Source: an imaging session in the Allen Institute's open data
# A perfect score the neuron did not earn: motor cortex around an almost free drink

One neuron in this mouse's motor cortex was wired to a water spout. When the cell brightened, the spout moved toward the mouth, and it arrived on all 320 completed trials. Yet the neuron rarely fired a burst while the spout was travelling. It fired most often afterwards, as the mouse drank. The spout was moved mostly by noise in the light measurement, which crossed the threshold several times a second.

The session therefore shows upper motor cortex when reward comes almost regardless of what the chosen cell does. The small group of recorded neurons was organised around the drink. Some fired during it, others as steady licking broke up, and one filled the pause before the next trial. The clearest response to water lost two thirds of its size in 50 minutes.

## The circuit and the task

The cells lay about 125 µm deep in primary motor cortex, at the top of layer 2/3. Pyramidal neurons in this layer combine input from sensory cortex, frontal cortex and thalamus, and they excite the layer 5 neurons that send commands to the brainstem and spinal cord. Other work shows that mice can learn to control such cells when reward depends on their calcium signals (Clancy et al., 2014; Hira et al., 2014).

The mouse was a head-fixed, five-month-old female carrying the red calcium indicator jRGECO1a under the Thy1 promoter, which labels mainly excitatory neurons. She also carried a genetic handle on noradrenaline neurons and had received a virus aimed near the locus coeruleus, but no signal here could be identified as noradrenergic. Of 19 hand-picked regions imaged at 19 frames per second, 11 had the size and behaviour of cell bodies. They showed transients, brief rises in fluorescence that probably mark bursts of spikes. The other eight were dominated by tissue movement or noise.

Each trial began with the spout withdrawing and a sound cue. Whenever the chosen cell, the conditioned neuron, exceeded a fixed brightness, the spout could step forward. Eleven steps covered the required 7 mm, with 10 s allowed, and a lick then released water. The next trial began only after a drinking period and half a second with the cell below threshold. A typical cycle took 8.6 s. The mouse was already licking before the spout arrived on 96% of trials, and did so from the start, so she probably knew the apparatus. Licks registered only on contact, so any made while the spout was out of reach went unseen.

## 1. Noise was enough to move the spout

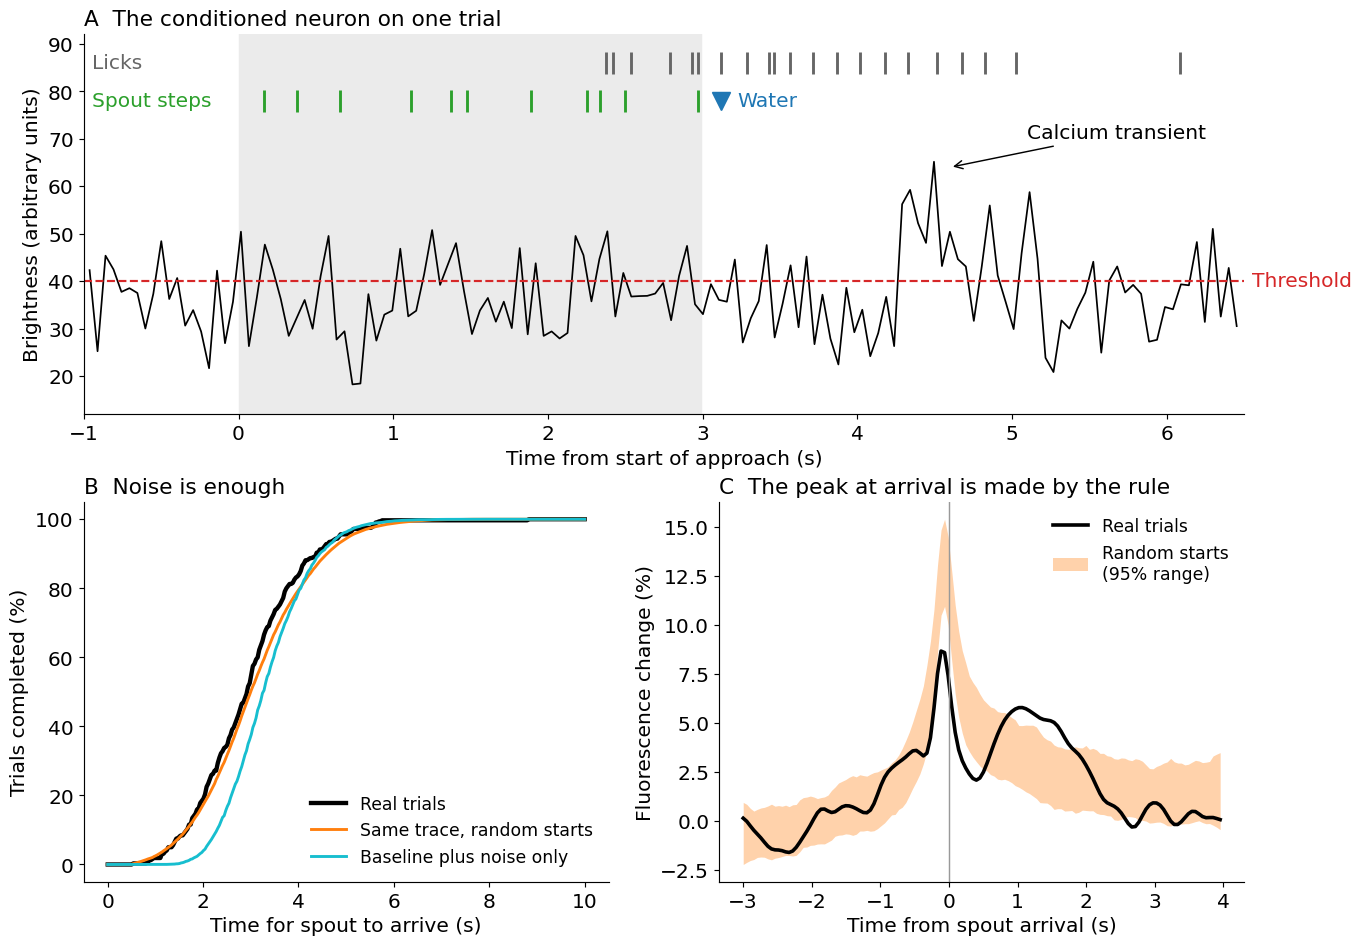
The conditioned neuron was dim. Its threshold sat 12% above resting brightness, while its random frame-to-frame flicker had a standard deviation of 23%. The flicker made up three quarters of the signal's variance and behaved like the noise of counting few photons. As a result, 31% of all frames exceeded threshold. Panel A shows a trial on which the spout completes its journey with no visible transient. A real one follows during the drink.

The link from cell to spout was working: steps followed bright frames by about 70 ms throughout the session. A reconstruction of that link predicted each trial's arrival time with a median error of 0.2 s, so it can be used to ask what other signals would have achieved (panel B). The real spout took a median of 2.9 s. The same trace, read from random starting moments, took 3.0 s, which was no reliable difference. A steady baseline with noise and no transients at all took about 3.2 s and succeeded on every simulated trial.

Only 5% of steps fell within a clear transient, the same as the share of time that transients occupied. Counting much weaker transients raised this to 16% of steps, in 13% of the time. Small, undetected spikes may have helped a little, but they were not needed.

Even the cell's apparent surge just before arrival was made by the rule (panel C). A journey must end on a bright frame, so averaging around arrival always produces a peak. It measured 8% on real trials and 12% on journeys started at random.

## 2. The conditioned neuron fired after the work was done

The neuron was nonetheless one of the more active cells, with 128 clear transients, the largest of which tripled its brightness. They came at 0.9 per minute during the approach and 5.9 per minute during drinking, when the spout had already arrived. In the one period when firing could bring water sooner, the cell was about as quiet as in its lull just after the drink (1.4 per minute).

The rule could fake some of this, because a burst tends to end the approach it occurs in. Journeys started at random share that bias, and it is too small. Real journeys contained 14 transients, against 35 for random ones (95% range 25–47). Between 0.5 and 2 s after arrival the pattern reversed, with 52 real transients against 24 (range 15–33).

This cell probably received input related to licking or to water in the mouth, and the task gave the circuit little reason to change that. Learning by reward needs outcomes that depend on activity. Here a burst could save a second or two, but silence never cost a drink.

## 3. The cells divided up the drink and its aftermath

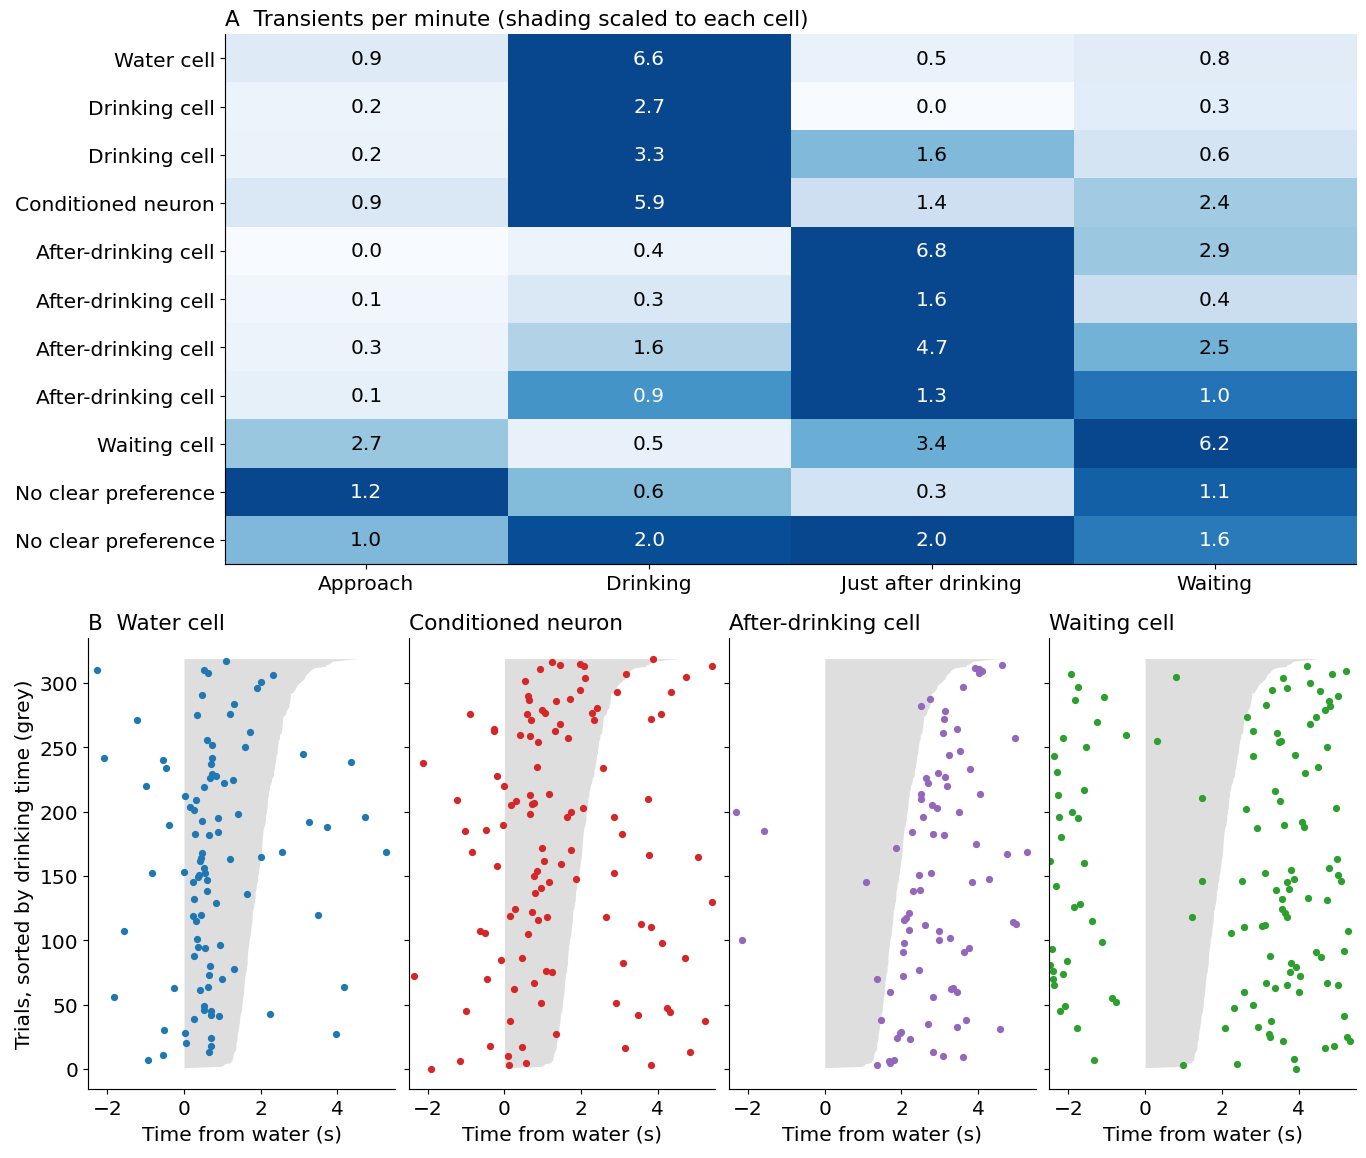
A drink here means the steady run of licks after water, up to the first pause of half a second. Nine of the eleven cells fired unevenly across the trial cycle (each p ≤ 0.005 against time-shifted activity), and eight of those preferred the same phase on odd and even trials. Four cells, including the conditioned neuron, preferred drinking. Four preferred the 1.5 s after the drink, one of them only narrowly. One preferred the remaining wait, firing 6.2 transients per minute then and only 0.5 during drinking. In panel B each dot is a transient, and the grey band is the drink.

Together they formed a loose sequence. The earliest cell, called the water cell here, fired a median of 0.7 s after delivery. The other drinking cells fired at 1.0–1.2 s, the after-drinking cells at 2.5–2.9 s and the waiting cell at about 3.5 s.

None of the nine preferred the approach. Across all eleven cells, that period held 0.7 transients per cell per minute, against 2.2 during drinking, 2.1 just after it and 1.8 in the wait. The seconds meant for brain control were the quietest part of the cycle for this group.

A glow shared by the surrounding tissue cannot explain cells that peak at different times. Tissue movement is also an unlikely cause: all nine preferences survived removal of the signal shared with the eight non-cell regions. The likely mechanism is that neighbouring neurons draw on different inputs, each reporting a different part of the act of drinking. The sequence need not be generated by connections among these cells.

## 4. Some cells fired as steady licking broke up, and fell quiet in the next trial

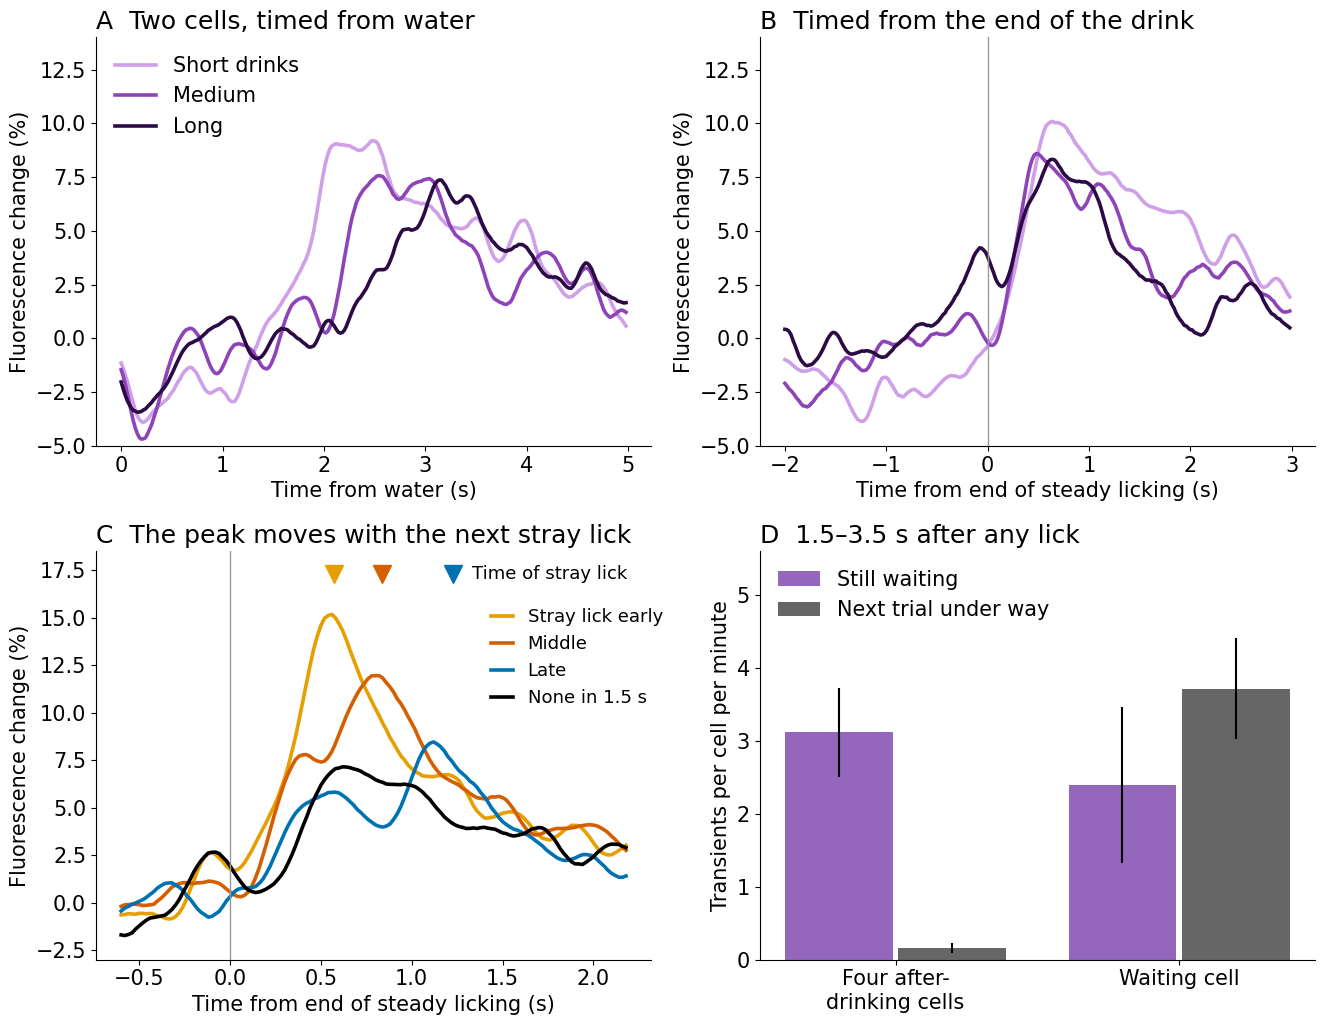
A cell that fires two or three seconds after water could be giving a delayed reward response, or it could be responding to the end of the drink. The mouse separated these by drinking for different lengths of time. Her short, medium and long drinks lasted a median of 1.5, 2.0 and 2.6 s.

The two most active after-drinking cells followed the tongue. Their combined signal reached half its rise at 1.7, 2.2 and 2.6 s after water for the three lengths (panel A). Measured from the drink's last lick, all three rises fell at 0.2–0.3 s (panel B), probably too late to command the stop. The clearer cell showed the same dependence in its individual transients, which came later after longer drinks (rank correlation 0.42). In the second cell only the average signal showed it.

The tongue had seldom finished, however. Three quarters of drinks were followed within 1.5 s by a stray lick, usually a single one, and the cells tracked that too. When it came at 0.6, 0.8 or 1.2 s, their signal peaked at 0.6, 0.8 or 1.1 s (panel C). The clearer cell began 26 transients in the third of a second before the first stray lick, against 15 expected (range 10–22). The 78 drinks with no such lick still ended in a 7% rise, about half the peak seen with an early one.

Their activity also depended on the trial. Waits varied in length, so at the same delay after a lick, 1.5–3.5 s, the mouse was sometimes still waiting and sometimes already in a new trial. The four after-drinking cells fired 3.1 transients per cell per minute in the first case and 0.16 in the second (26 transients in 125 s against 5 in 469 s, mostly from the two active cells; p < 0.001; panel D, with counting errors). The clearest cell produced none of its 95 transients during any approach, although approaches filled a third of the session. The waiting cell kept firing in the same comparison, so the start of a trial did not simply hide all transients.

One guess is that these cells take part in the mouth movements that follow a drink, such as single licks and swallowing, which the mouse abandons when a trial starts. Another is that local inhibition holds them down during preparation and rhythmic licking, then releases them. Other work offers precedents without deciding the matter. Cerebellar Purkinje cells change their firing ahead of the end of lick bouts (Gaffield et al., 2022), and orofacial cortex is briefly suppressed when a cue tells a trained mouse to prepare a delayed lick (Esmaeili et al., 2021).

## 5. The water cell's response faded

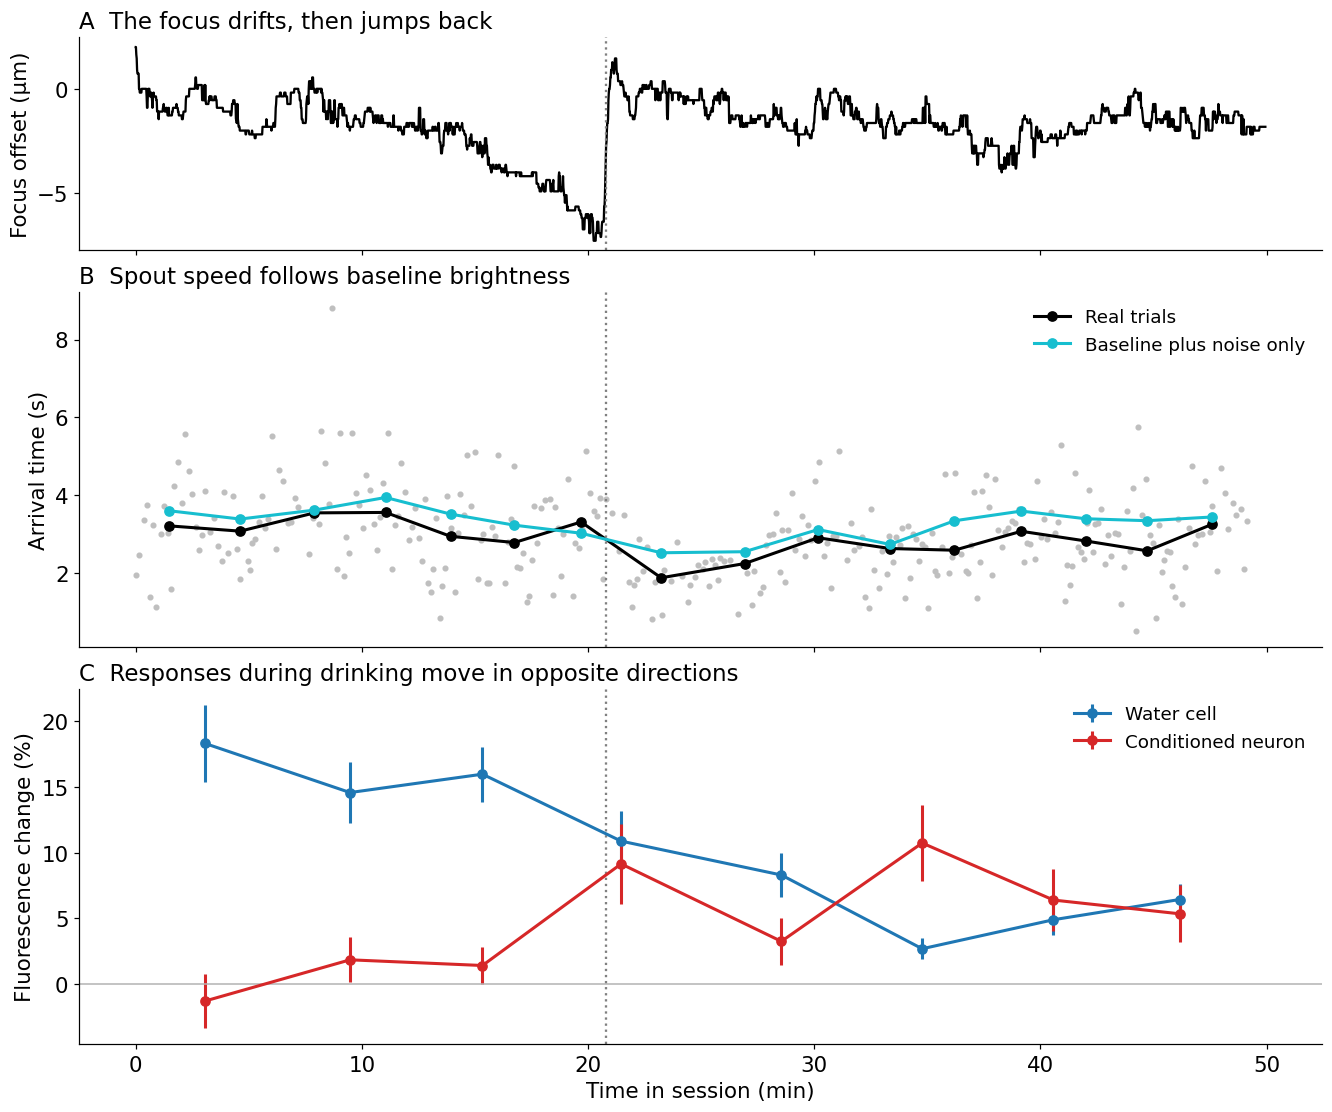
The water cell needed more than a moving tongue. On 70 trials the mouse licked the dry spout steadily for at least 0.9 s before water came. The cell brightened by 2% during those dry licks and by 15% after water on the same trials, although licking quickened only from 5.5 to 6.8 per second. It could be responding to the water itself or to the different mouth movements of real drinking.

Its response shrank over the session (panel C, with standard errors). In the first 80 trials, fluorescence rose by an average of 16.5% between 0.3 and 1.5 s after water. In the last 80 it rose by 5.7%. Its transients during drinking fell from 12.0 to 5.4 per minute. The decline was slow: on single trials, the time since the previous drink made no detectable difference.

Loss of signal is an unlikely cause. The cell's mean brightness changed by less than 3%, and the focus in the two periods differed by less than 1 µm. The other three drinking cells responded at least as strongly in the last quarter as in the first, and the waiting cell went from 21 transients to 48. Licking did slow slightly, but most of the decline remained after allowing for the rate and timing of licks.

Pyramidal cells in motor cortex are known to respond to a novel reward and to habituate over days of conditioning (Lee et al., 2022). This cell may show a within-session version of that. Falling thirst or arousal over 320 drinks would fit equally well.

## 6. The one sudden improvement came with a change of focus

The spout was faster in the middle half of the session, at a median of 2.6 s, but the gain did not last. It took 3.1 s in the first 40 trials and 3.0 s in the last 40 (p = 0.4). The sharpest speed-up, from 3.5 to 1.9 s between consecutive sets of 20 trials, could easily pass for learning.

It coincided with an optical event (panels A and B of the last figure). The focal plane had drifted by about 6 µm, and at minute 21 it jumped back, presumably because it was corrected. Most regions brightened, the conditioned neuron by about 6%. With the threshold inside the noise, so small a change matters. The cell's baseline plus noise predicts up to half of that sharp drop, and most of the smaller one between the 40 trials on either side (3.0 to 2.3 s, against a real 3.0 to 2.0 s). It also followed arrival time across the session (correlation 0.79 across 20-trial blocks), though that baseline may include some real activity.

The mouse gained nothing. A brighter cell also took longer to stay below threshold between trials, so across the same sets of 20 trials that wait grew from 1.3 to 5.3 s, and rewards fell from 6.5 to 5.2 per minute.

One result does suggest a change in the neuron itself. Its response during drinking grew from 0.3% in the first quarter to 5–7% in the later three, and its transients during drinking rose from 2.1 per minute to between 5.6 and 8.8. Its signal early in the approach showed no lasting growth. It is tempting to think that the circuit recruited the right cell at the wrong time. But the main step came close to the focus jump, the trend across blocks was marginal (p = 0.04), and two unconditioned cells also drifted upward during drinking, so ordinary changes in state, movement or focus remain a sufficient explanation.

## 7. A regular behaviour came with rare, loosely shared events

The mouse drank on every trial, but no cell produced a clear transient on every trial. Each fired only 0.4–3.1 per minute and took part in 7–42% of trial cycles. An average cycle recruited 2.4 of the eleven cells. Even the water cell gave a clear transient within 1.5 s of only 21% of rewards.

The median transient was a 47% rise, and transients fell to half in roughly half a second. The smooth averages of 5–15% described above therefore mix a few large events with many trials on which little was detectable. These rates are lower bounds on firing, since single spikes would mostly be lost in the noise. Downward deflections of the same size were rare, 19 against 866 upward ones, so few of the events can be flicker. Movement can also make upward events, but removing the movement signal lowered the count by only 15%.

The cells were weakly coupled. The median correlation between pairs was 0.06, or 0.11 once the diluting effect of flicker is allowed for. On that scale, cells preferring the same phase correlated at 0.24 and other pairs at 0.08. The highest value was 0.36, which argues against any cell having been counted twice. Transients in two cells coincided within a quarter of a second 103 times, against about 62 by chance. Shared timing in the trial raised the expectation to 80 (range 64–103), leaving only marginal evidence for further synchrony. A downstream neuron could read the phase of the drink from bursts like these, but it would have to pool many cells.

## 8. The largest apparent responses came from moving tissue

The brain slid sideways by about 3 µm between the wait and the moment of reward. The shift built up during the approach, and at a given time it was larger when the spout was closer (correlation 0.30). This suggests that the mouse tracked the spout and adjusted her posture or mouth before touching it. The quiet of the cells during the approach probably does not reflect an idle animal.

That movement gave the eight non-cell regions, most of them small, impressive task signals. One dimmed by 34% just after the spout withdrew, another by 16% during drinking, and three brightened by about 10% during the approach. In a mouse prepared for studying noradrenaline, these could be mistaken for axons reporting cue and reward. However, their brightness jumped whenever the microscope repositioned its measuring outlines, by about 6–15% per micrometre, compared with 1–4% for the cell bodies. Some may be clumps of indicator, which is known to collect in lysosomes in these mouse lines (Dana et al., 2018). Any neural signal in them cannot be separated from the movement.

## What this session shows

These are eleven selected cells in one mouse on one day, so the proportions do not describe the layer as a whole. Within that limit, neighbouring neurons in upper motor cortex distinguished steady drinking, the broken licking that followed it and waiting, and most were quiet while the next drink approached. The conditioned neuron belonged with the drinking cells. Its perfect score says nothing about whether the mouse could have learned to control it, because the task never required her to.

